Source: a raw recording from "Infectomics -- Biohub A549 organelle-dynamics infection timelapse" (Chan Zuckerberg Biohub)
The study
Live human lung adenocarcinoma A549 cells carrying a fluorescent organelle reporter and a viral-infection sensor are filmed on the Mantis label-free and light-sheet microscope, to follow organelles with and without flavivirus. With this marker there are six uninfected fields (well B1) and six Zika virus fields, MOI 5 (well B2).

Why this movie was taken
It is one uninfected control field (no virus or vehicle), for comparison with infected wells. Top panel: fluorescence, green = TOMM20 (mitochondria), magenta = mCherry infection sensor. From general knowledge, not the record, such sensors are anchored in the endoplasmic reticulum and move into the nucleus when cut by viral protease. Bottom panel: label-free phase, same field, one plane. 66 frames, 30 min apart, 3.5 to 36 h after the plate's other wells were infected (taking the archive's time as the first frame); 0.186 µm per pixel. Fluorescence is a projection that may not span the cells' full depth, shown at gamma 0.7 with fixed contrast; bright parts can saturate. Bleaching, drift and focus are uncorrected. Fields of one well may overlap. The field was not chosen for its content and may be uneventful.

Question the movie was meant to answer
Without virus, what do the cells, their mitochondria and the sensor's location and brightness do over this period, if anything?

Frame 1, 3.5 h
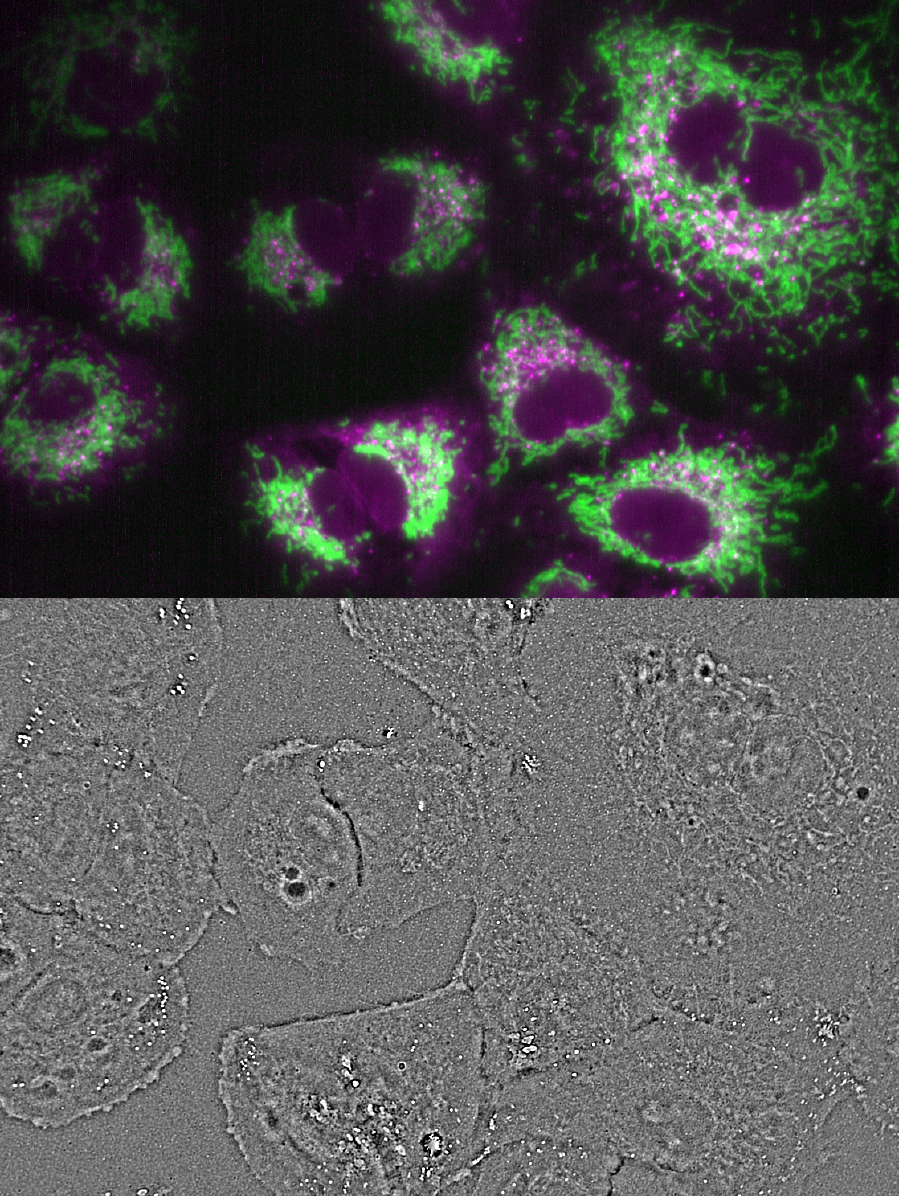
These A549 cells are flat epithelial tumour cells that normally crawl, touch and divide. TOMM20, an import receptor of the mitochondrial outer membrane, outlines networks that fuse, divide and travel along microtubules, supplying ATP and metabolites. The mCherry sensor is thought to sit on the ER until a flavivirus protease frees it to enter the nucleus. With no virus here, the movie tests how far mitochondria and sensor change on their own through growth, crowding, division or imaging stress.

The cells now look healthy: they are well spread, with thin ruffled margins beside open substrate and contacts with neighbours. Their mitochondria are mostly tubular, dense around nuclei and sparser toward the periphery, with no widespread fragmentation. The large cell with two closely apposed nuclear profiles, probably binucleate, has an especially extensive network. Several other nuclei lie in pairs with mitochondria capping their outer sides; one pair has a clear cell border between them, so these may be recent sisters, though no division has been seen.

The sensor is mainly in perinuclear puncta, perhaps lysosomes holding acid-resistant mCherry, yet nuclei already carry a dim, even signal. Without virus, that signal is a baseline (leaked or uncleaved reporter, or out-of-focus light), so nuclear mCherry alone cannot signify infection. Expression of both reporters varies between cells.

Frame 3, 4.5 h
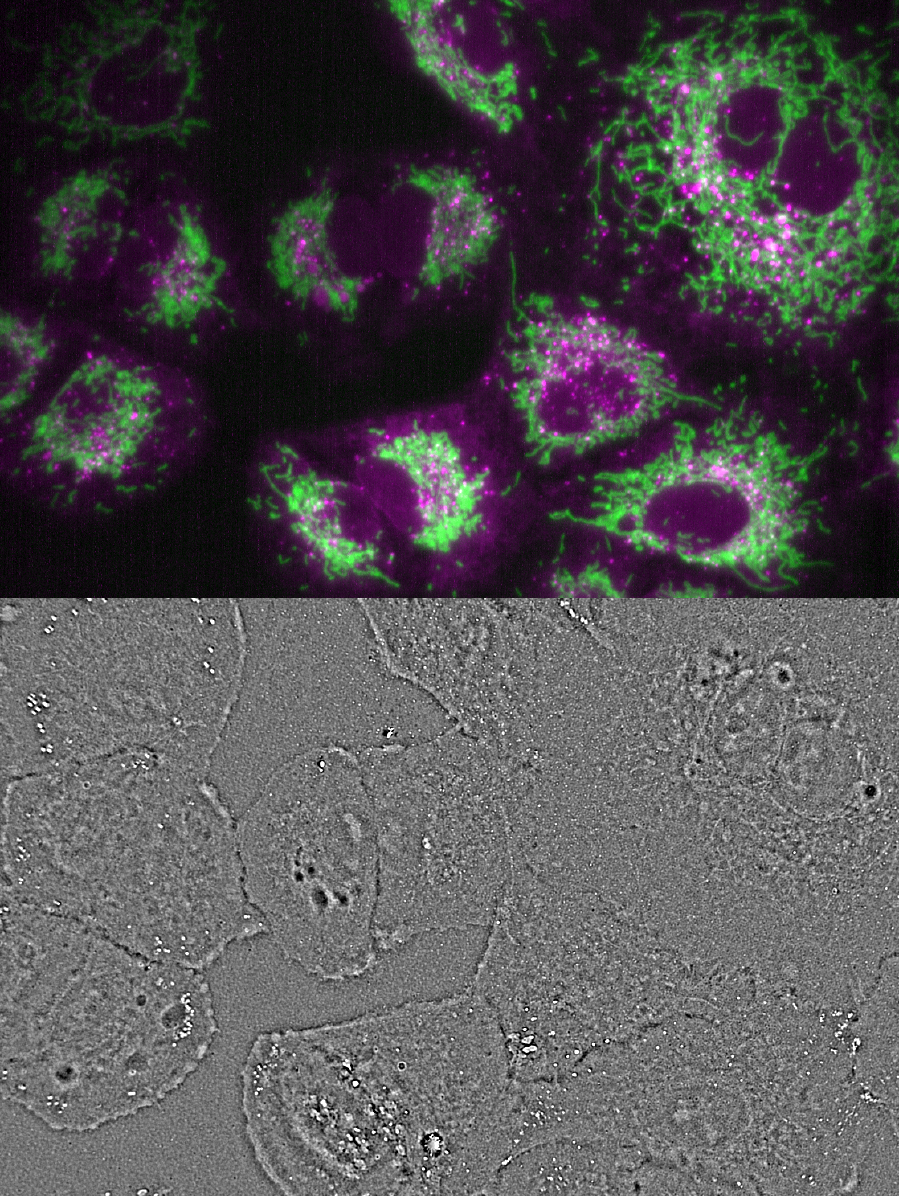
The cells keep remodelling their interiors while largely holding their places; the shared shift of all cells is stage drift rather than migration. Mitochondria rearrange within each half hour: the central cell extends thin tubules toward its neighbours, and the binucleate cell's network opens into longer, looser strands on one side. Motor-driven transport along microtubules, with fusion and fission, probably does this; 30-min sampling cannot separate them. The networks remain tubular, arguing against acute imaging stress. A mitochondrial strand now runs between the two nuclei with no visible cell border, supporting a binucleate cell.

In the central cell, sensor puncta spread over the nucleus by 4.0 h and more so by 4.5 h. They stay discrete, while the even nuclear signal does not clearly rise, so these are probably vesicles above or below the nucleus, or a focus shift, rather than released reporter.

The paired cells' dark cleft narrows to a fine line, suggesting their contact is tightening. No cell divides or dies.

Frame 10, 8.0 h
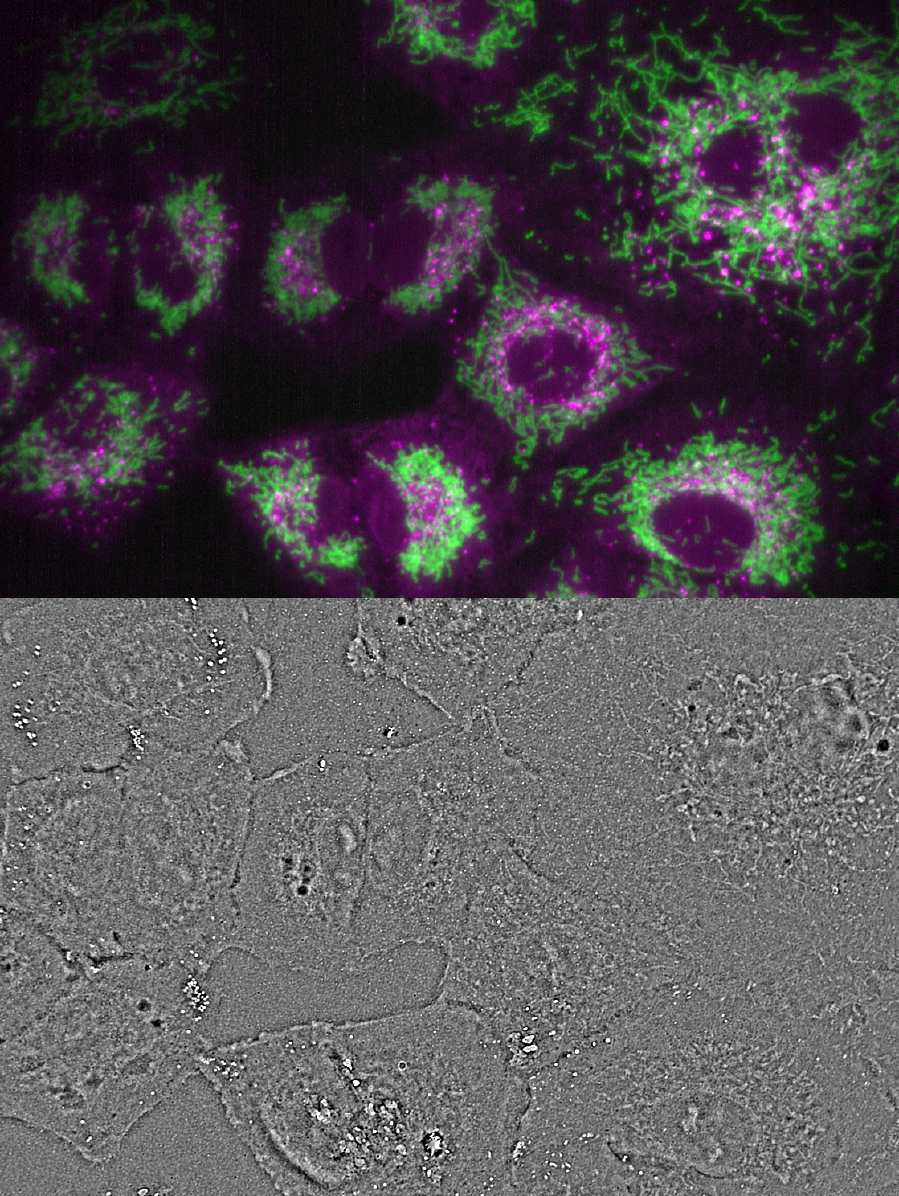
The cells are spreading into free substrate and tightening into a more continuous sheet, as epithelial cells do when lamellipodia meet and junctions probably form. The smooth, convex margin of the lower-left cell gives way to a pointed front that reaches the cell below the gap, so the open channel becomes an enclosed pocket. The rounded member of the central pair flattens against its neighbours into a more angular outline.

The binucleate cell's nuclei shift relative to each other and separate slightly, with mitochondria and sensor puncta filling the space between them. Its outer mitochondria spread as loose tubules and short separate pieces, while its perinuclear network stays dense. This suggests outward transport with some fission rather than general fragmentation.

In the central cell, puncta over the nucleus thin out, then partly reappear after a brief focus change at 7.5 h; this favours vesicles above or below the nucleus. The even nuclear signal does not clearly rise, and no cell divides or dies.

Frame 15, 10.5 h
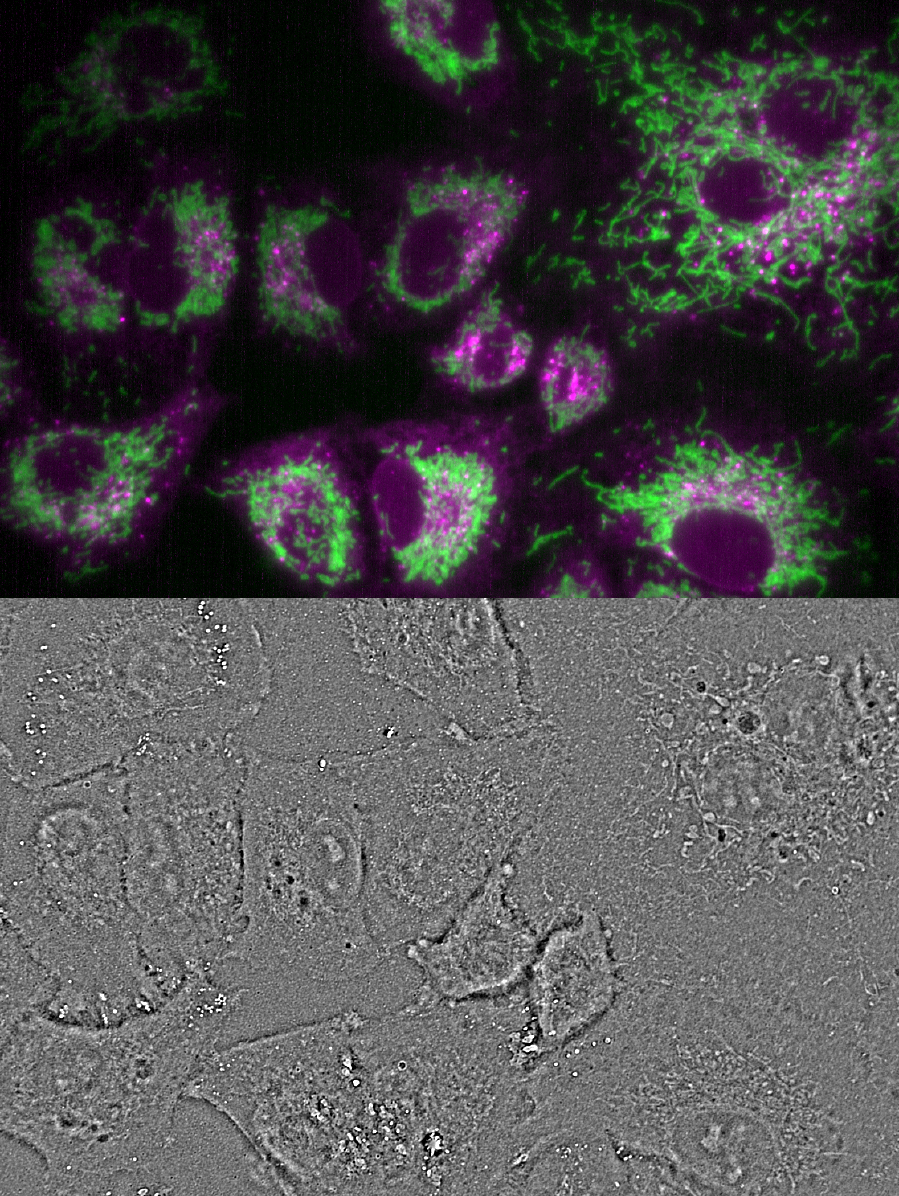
The central cell divides, showing that this uninfected culture is still cycling. At 9.0 h it is flat and interphase-like; by 9.5 h it has pulled in its margins, leaving thin attachments, and its tubular mitochondria have become short pieces. In other mammalian cells, mitotic kinases activate DRP1 to fragment mitochondria so both daughters inherit them; that probably happens here, because neighbours keep long tubules.

By 10.0 h the cell is rounded, and organelles surround a dark centre, probably chromosomes and spindle. The even nuclear sensor signal is gone there, as expected if the envelope opened and diffuse reporter dispersed. Sensor puncta are coarser and survive division as discrete vesicles. By 10.5 h two smaller daughters each hold mitochondria and puncta and begin re-spreading. Mitosis thus relocates both markers without virus.

In the central pair, the right-hand cell's mitochondria now encircle its nucleus rather than capping one side.

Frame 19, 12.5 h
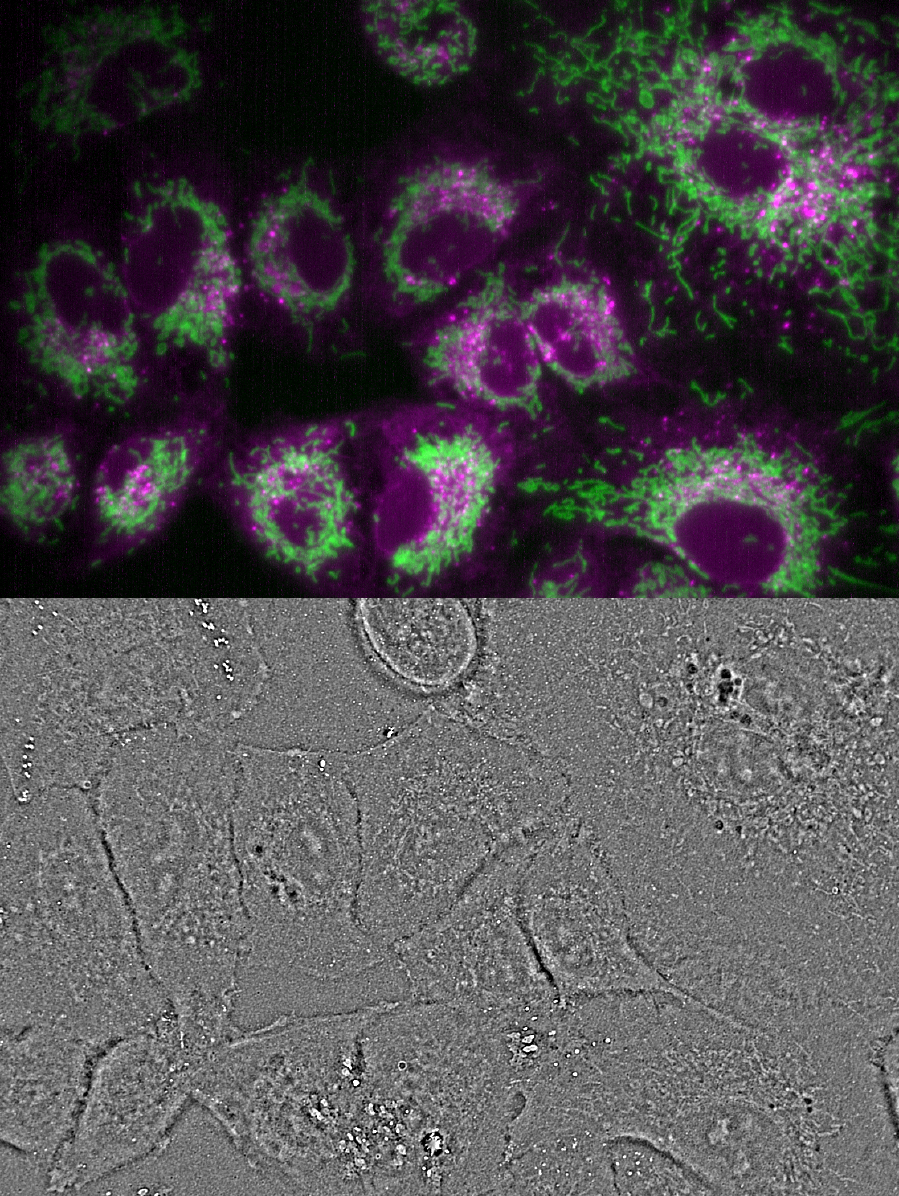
The culture keeps cycling: the earlier daughters return to interphase as a second cell divides and a third probably enters mitosis. The daughters spread and flatten, and by 11.0 h each again has a nucleus with dim, even sensor signal, as expected if rebuilt envelopes re-import or enclose diffuse reporter. This regained signal occurs without virus. Their coarse puncta spread into finer ones, and mitochondria extend as tubules, probably as mitotic fission subsides and fusion and transport resume. The nuclei end up close to the shared border with mitochondria mostly on the outer sides, so the similarly arranged pairs seen at the start may indeed have been sisters.

The lower-left cell is flat at 11.0 h, round at 11.5 h and two daughters by 12.0 h, so rounding and cleavage take about an hour or less. By 12.5 h the top cell has rounded, and its mitochondria are short and scattered with no clear nuclear void. Non-dividing neighbours keep tubular networks.

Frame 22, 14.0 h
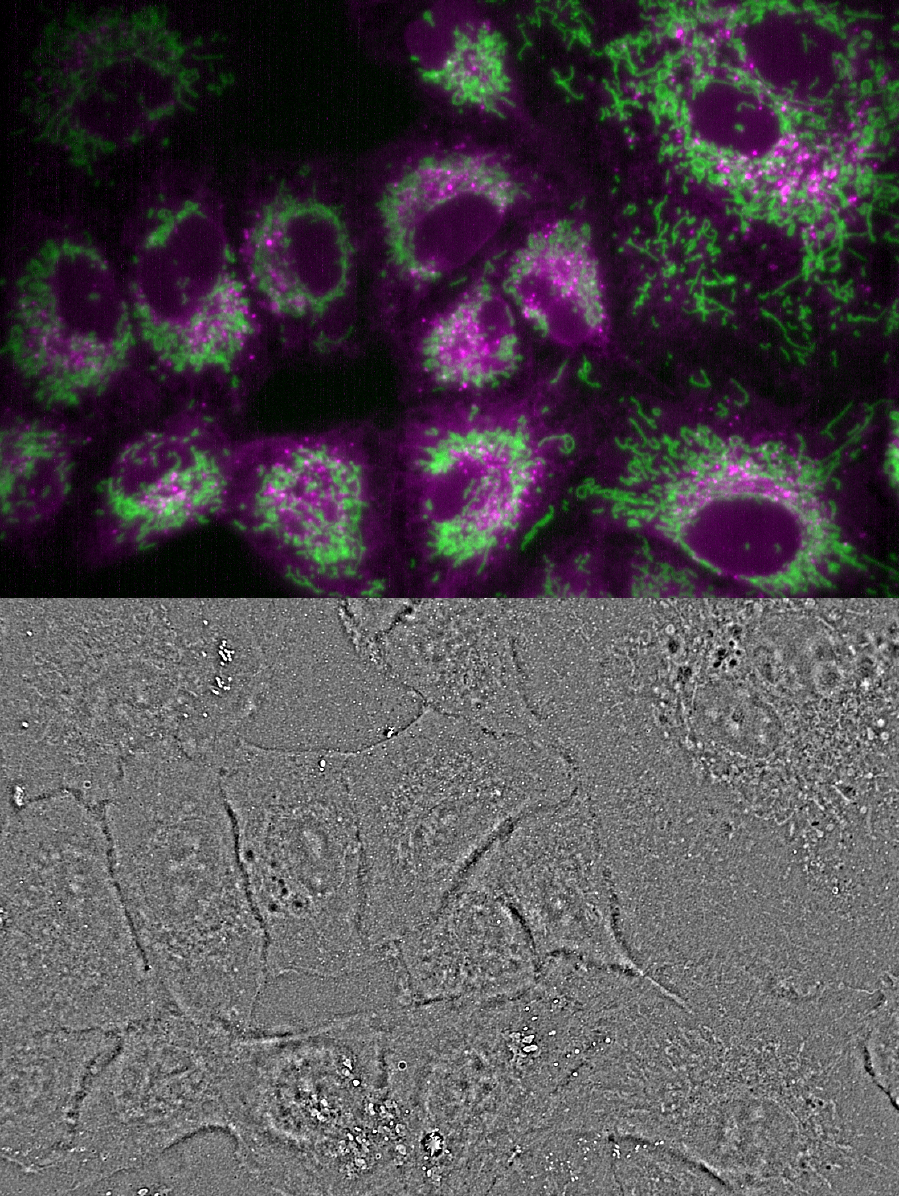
The top cell probably completes division, bringing the count to three. By 13.0 h its rounded body has become much smaller, with its likely sister mostly beyond the field edge. By 14.0 h the visible daughter is flat again, its dimly sensor-positive nucleus offset from a compact mitochondrial cluster. The lower-left daughters also spread and rebuild longer mitochondrial tubules.

The small adjoining cells, probably the first division's daughters, lose their mirror-image layout. From 13.5 h mitochondria and puncta overlie their nuclei, and the right-hand nucleus lies toward one end by 14.0 h. Nuclear repositioning and microtubule transport probably reorganise them, so a paired layout may mark only recent sisters.

The cell above the enclosed pocket advances into it, narrowing the free substrate. The binucleate cell's outer mitochondria become a patch of short, curled tubules partly separated from its perinuclear network, while neighbours stay tubular, suggesting local redistribution with possible fission. Even nuclear sensor signal does not clearly rise.

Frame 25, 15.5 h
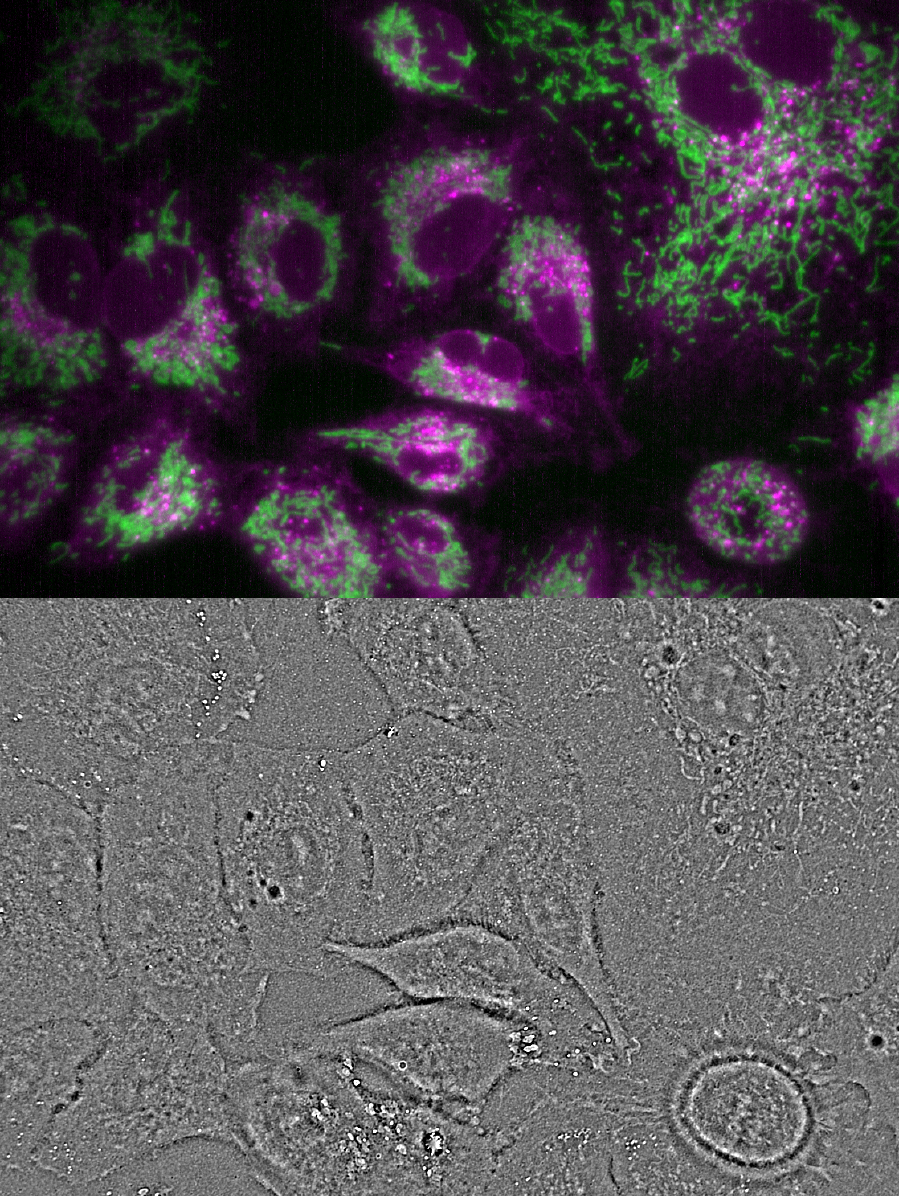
A fourth cell divides and a fifth enters mitosis, so cycling continues without virus. The cell below the first division's daughters surrounds its nucleus with mitochondria at 14.5 h. By 15.0 h it is compact, with short mitochondria around a dark centre lacking the even sensor signal, and by 15.5 h two small daughters replace it. The large flat cell beside it rounds up between 15.0 and 15.5 h, leaving thin retraction fibres on the substrate; its mitochondria are now short pieces around a dark centre.

One of the first division's daughters narrows into a spindle shape as surrounding contacts open, probably because its dividing neighbour pulled in. Its nucleus looks two-lobed from 15.0 h, with mitochondria between the lobes at 15.5 h; this could be a lobed nucleus or a segregation error.

The binucleate cell's outer patch regains longer tubules and rejoins its perinuclear network, so the earlier shortening and separation were reversible, probably through fusion and transport.

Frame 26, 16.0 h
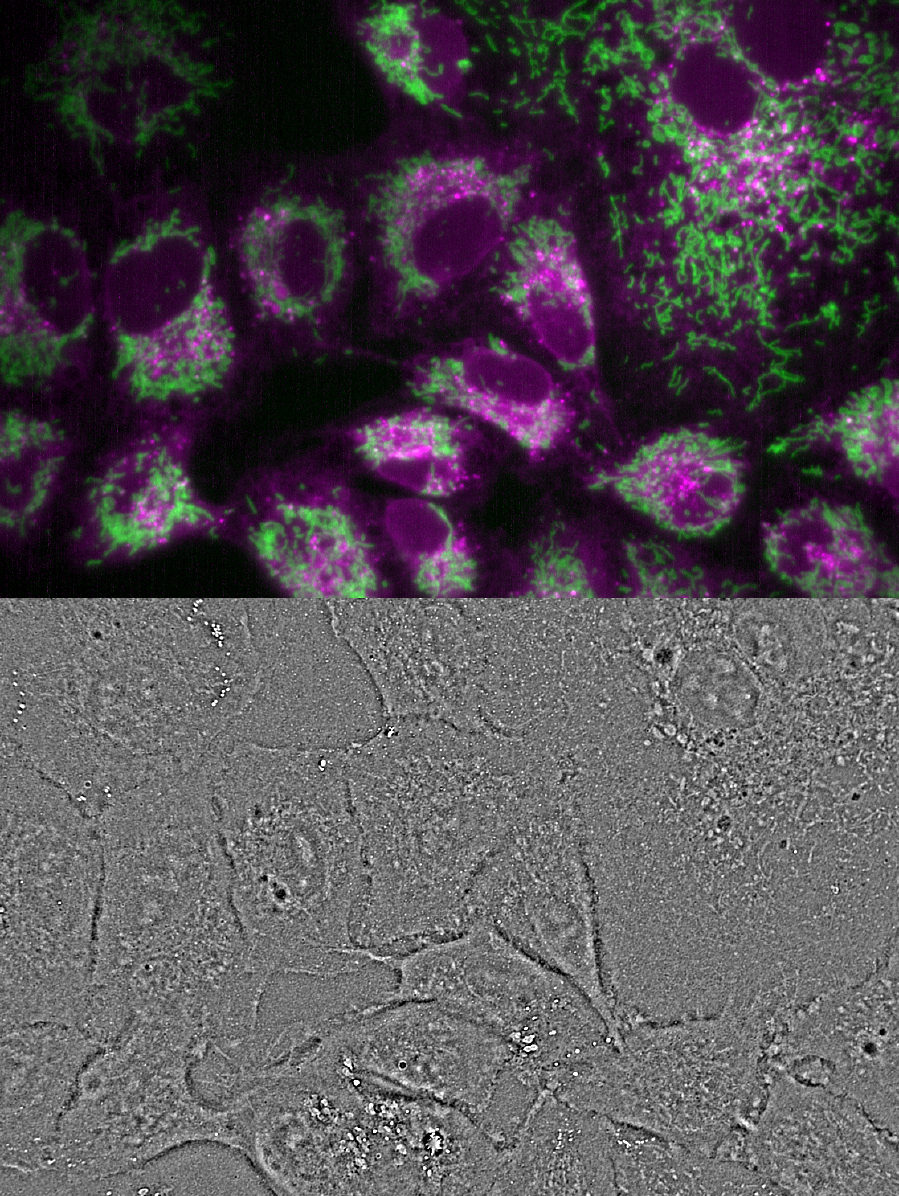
The fifth cell completes division, and its two daughters have already re-spread. At 15.5 h it was a sphere of short mitochondria; by 16.0 h two flat cells share a new border, so cleavage and much of the spreading took under 30 min. The old retraction fibres probably guided this by marking adhesion sites. The daughters' mitochondria are already lengthening into tubules, and dim nuclear areas are visible near their shared border, with most mitochondria toward the outer sides, again the recent-sister layout.

The spindle-shaped cell broadens and regains contact with its neighbour as the surrounding gap narrows. Its nucleus is now a single smooth oval, so the two lobes were probably a temporary fold or indentation from squeezing, not a segregation error. Below it, one daughter of the fourth division shows an even, dim nuclear sensor signal again.

The binucleate cell's outer mitochondria look shorter and more curled again, suggesting that its fission–fusion balance fluctuates.

